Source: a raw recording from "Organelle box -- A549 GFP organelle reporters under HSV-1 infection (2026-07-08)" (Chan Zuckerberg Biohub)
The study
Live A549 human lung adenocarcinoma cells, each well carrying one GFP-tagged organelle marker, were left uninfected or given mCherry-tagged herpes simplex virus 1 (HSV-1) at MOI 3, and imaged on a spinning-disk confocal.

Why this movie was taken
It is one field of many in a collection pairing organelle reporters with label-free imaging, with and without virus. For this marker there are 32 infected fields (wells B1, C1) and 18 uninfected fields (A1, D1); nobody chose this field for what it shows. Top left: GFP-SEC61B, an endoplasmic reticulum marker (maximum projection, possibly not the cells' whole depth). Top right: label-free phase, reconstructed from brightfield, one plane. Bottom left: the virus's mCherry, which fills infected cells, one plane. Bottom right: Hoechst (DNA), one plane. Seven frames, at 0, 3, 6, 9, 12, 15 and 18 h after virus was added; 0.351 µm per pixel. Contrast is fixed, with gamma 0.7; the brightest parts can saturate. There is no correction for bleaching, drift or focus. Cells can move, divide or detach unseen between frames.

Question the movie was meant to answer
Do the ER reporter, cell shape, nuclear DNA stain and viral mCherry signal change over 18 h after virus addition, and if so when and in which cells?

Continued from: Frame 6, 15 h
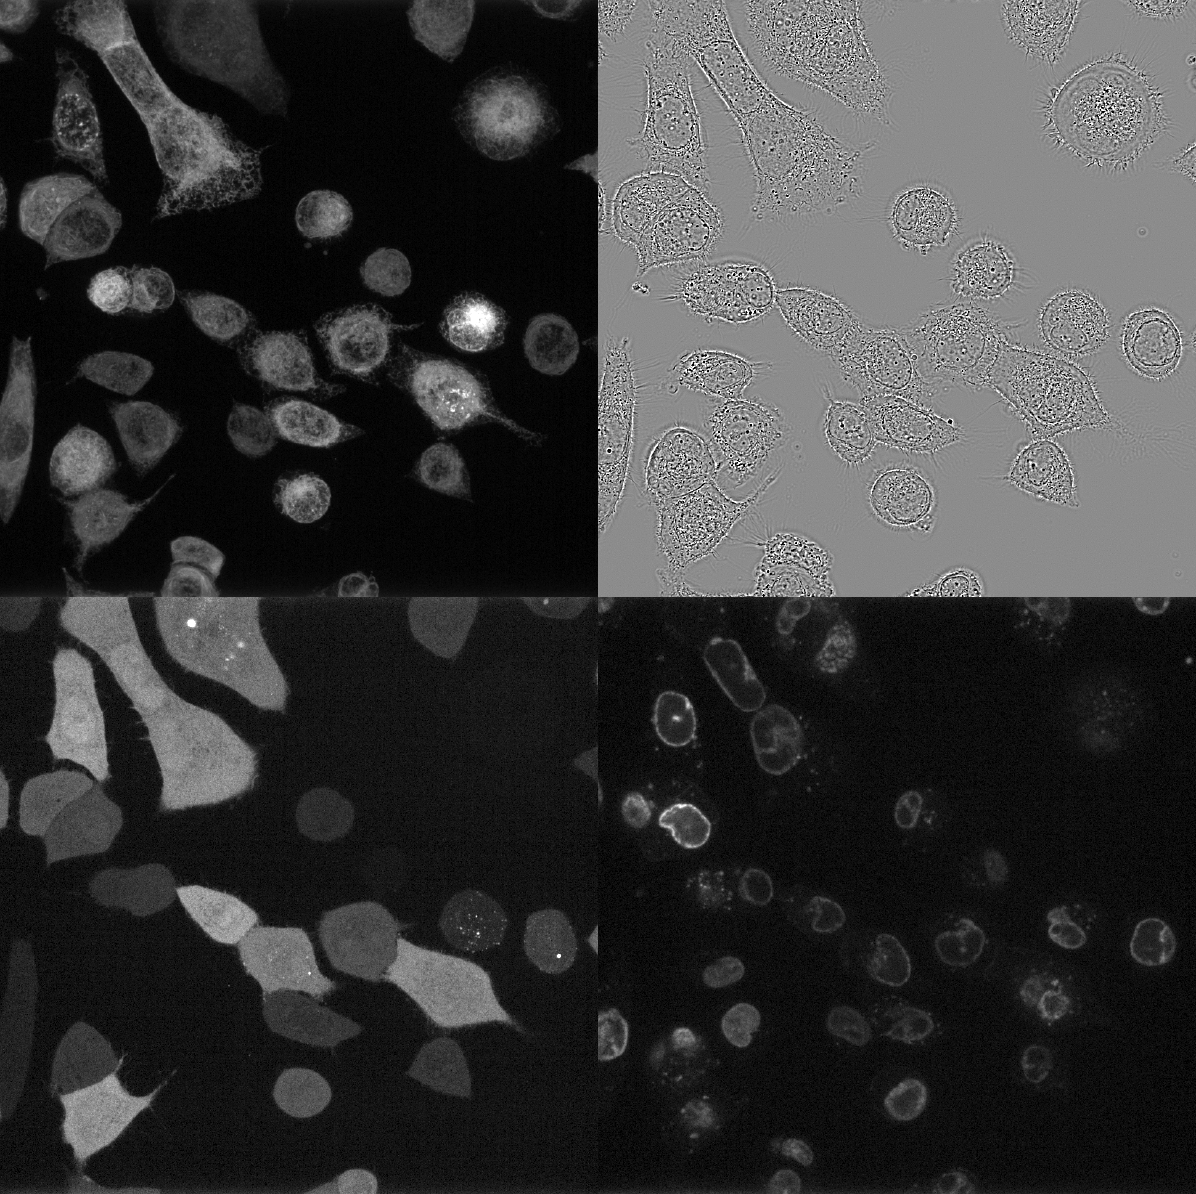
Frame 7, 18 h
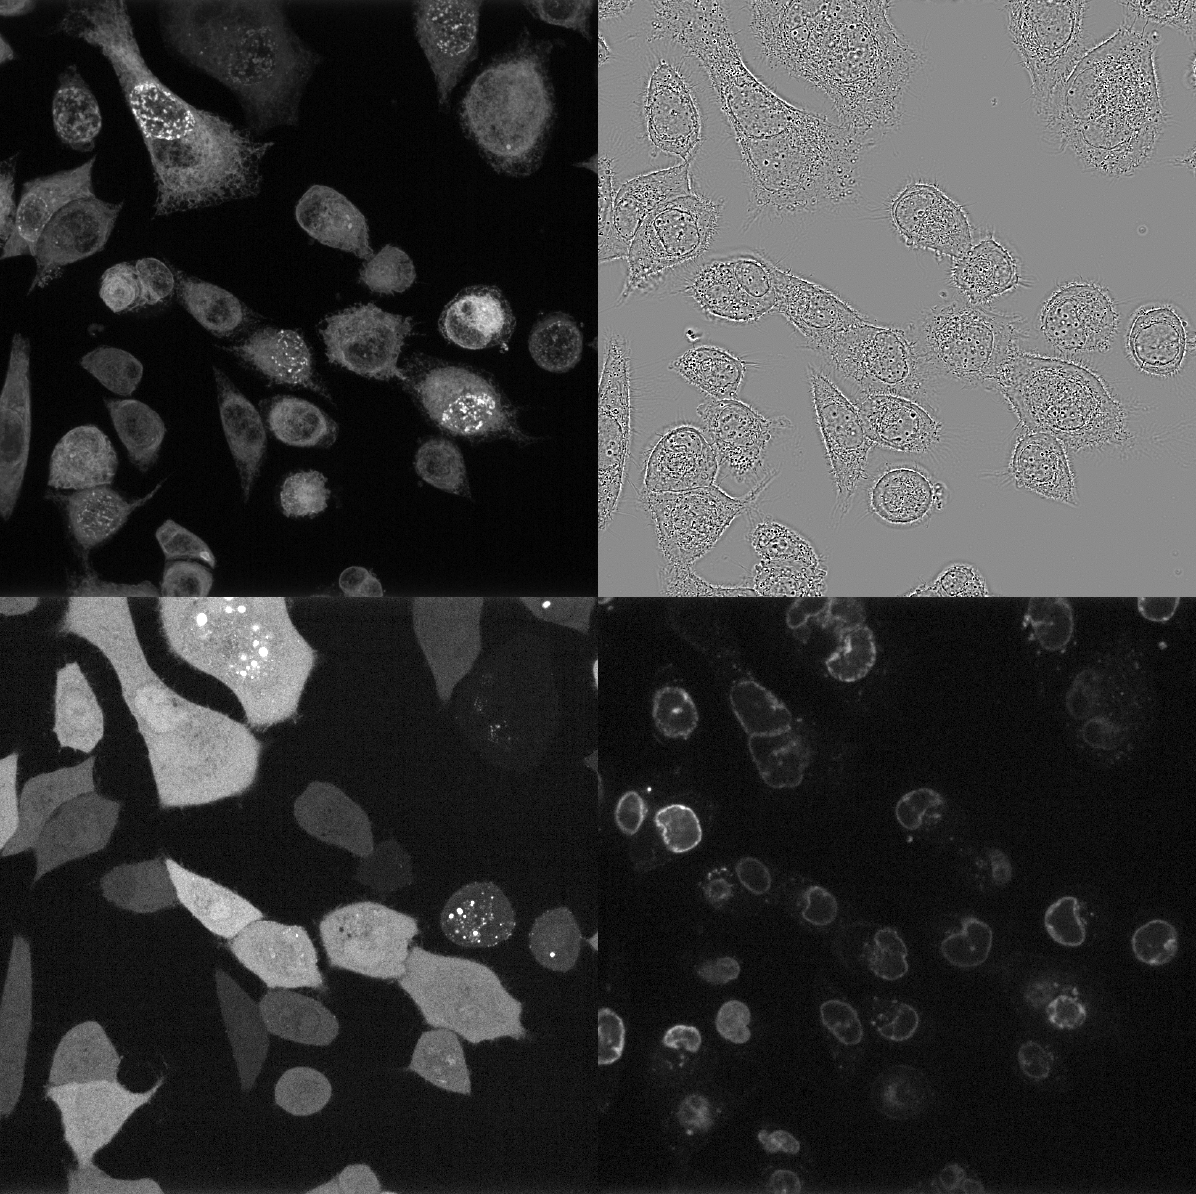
The infection has entered a late phase in which the nuclear envelope region of the ER is reorganised. SEC61B now forms dense bright spots confined to the nuclear area in the diamond cell, the upper nucleus of the fused cell, one chain cell and the angular lower-left cell. In the diamond and fused cells only one of two nuclei carries dense spots. This confinement favours altered nuclear membrane over randomly placed aggregates, though a projection cannot tell surface from interior. In other cells, electron microscopy found an enlarged nuclear surface in wild-type HSV-1 infection, but marked membrane folds mainly with a Us3-deletion mutant (PMC6584977). mCherry level alone does not predict the spots: a moderately positive cell at upper right has them, while the bright first chain cell has few.

The elongated cell, positive since 6 h, has drawn in from about 610 to 380 µm² and lost its peripheral ER fringe, leaving spotted SEC61B mostly over the nucleus.

The fused cell's two rimmed nuclei now touch, further supporting a shared cytoplasm. mCherry rises sharply in several later positives but little in the earliest. Large mCherry globules grow in the nearly reporter-free cell and the bright sphere without matching SEC61B spots, so they are probably not ER.

The large upper-right cell becomes faintly positive as it respreads, and several other rounded positives also respread, so rounding was not terminal. The two compact lower-left cells stay negative, with evenly filled nuclei.

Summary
A549 cells carry GFP-SEC61B in an ER continuous with the nuclear envelope. HSV-1 uses the nucleus to replicate and the ER to make glycoproteins, so it is known to reshape both. From 0 to 3 h the cells crawled and reshaped without detectable mCherry. By 6 h many had rounded and their ER had retracted with the cell body, while only two were distinctly mCherry-positive. By 9 h a minority expressed mCherry clearly, the elongated upper-left cell had chromatin pushed to its nuclear rim, probably by a growing replication compartment, and two cells on the right had probably fused into a diamond-shaped, two-nucleus cell. Expression spread at 12 h, when a second pair probably fused, and reached most cells by 15 h, with many rimmed nuclei. SEC61B then gathered into bright spots over the nucleus, first in early positives at 15 h and in more cells at 18 h. Much of the peripheral ER stayed reticular, but the elongated cell contracted and lost its fringe. Several rounded cells respread, and two compact lower-left cells stayed negative with filled nuclei.

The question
Largely answered. mCherry changes clearly: barely detectable in two cells at 6 h, strong in a few at 9 h, and present in most by 15–18 h. DNA stain moves to the nuclear rim from 9 h, mainly in positive cells, although a few partly rimmed nuclei appeared in cells without clear mCherry. The ER retracts with rounding from 6 h, then forms nuclear-area spots in some positives at 15–18 h. Shape changes from 6 h but does not track mCherry. Labelled cells covered 53% of this field at 0 h and about 30% at 12 h; two other infected fields shrank similarly. In three uninfected fields, from both control wells, cells stayed flat, divided and covered more area (for example 34 to 75%), without mCherry, comparable chromatin clearing or dense nuclear SEC61B spots. Rounding, rimming and spots are thus associated with virus treatment, although the inoculum itself is not controlled for. Single-plane Hoechst and mCherry limit intensity comparisons. The 6, 9, 15 and 18 h frames are most informative.

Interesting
SEC61B spots may depend on each nucleus's own infection stage. In both probable fused cells one nucleus has dense spots at 18 h while its neighbour in the same cytoplasm has few; in the upper-left one, the spotted nucleus was rimmed earlier. They could be altered nuclear membrane or reporter aggregates (moderate confidence). Correlative electron microscopy with lamin and viral egress-protein staining would distinguish these.

Rounding often preceded mCherry and partly reversed as expression rose. Its absence from uninfected fields argues against handling or imaging stress alone and favours an early, transient response to virus or inoculum (the timing is clear, the trigger uncertain). Compare UV-inactivated virus and mock inoculum, with an adhesion marker.

Large mCherry globules grew from tiny specks at 12 h in the reporter-poor top cell, and from 15 h in the bright sphere. They could be viral assemblies, aggregates or lysosomes (low confidence). The top cell also has faint SEC61B spots over its nucleus at 18 h, but these show little match to the globules. Capsid, lysosome and nuclear-envelope staining in three dimensions would test this.

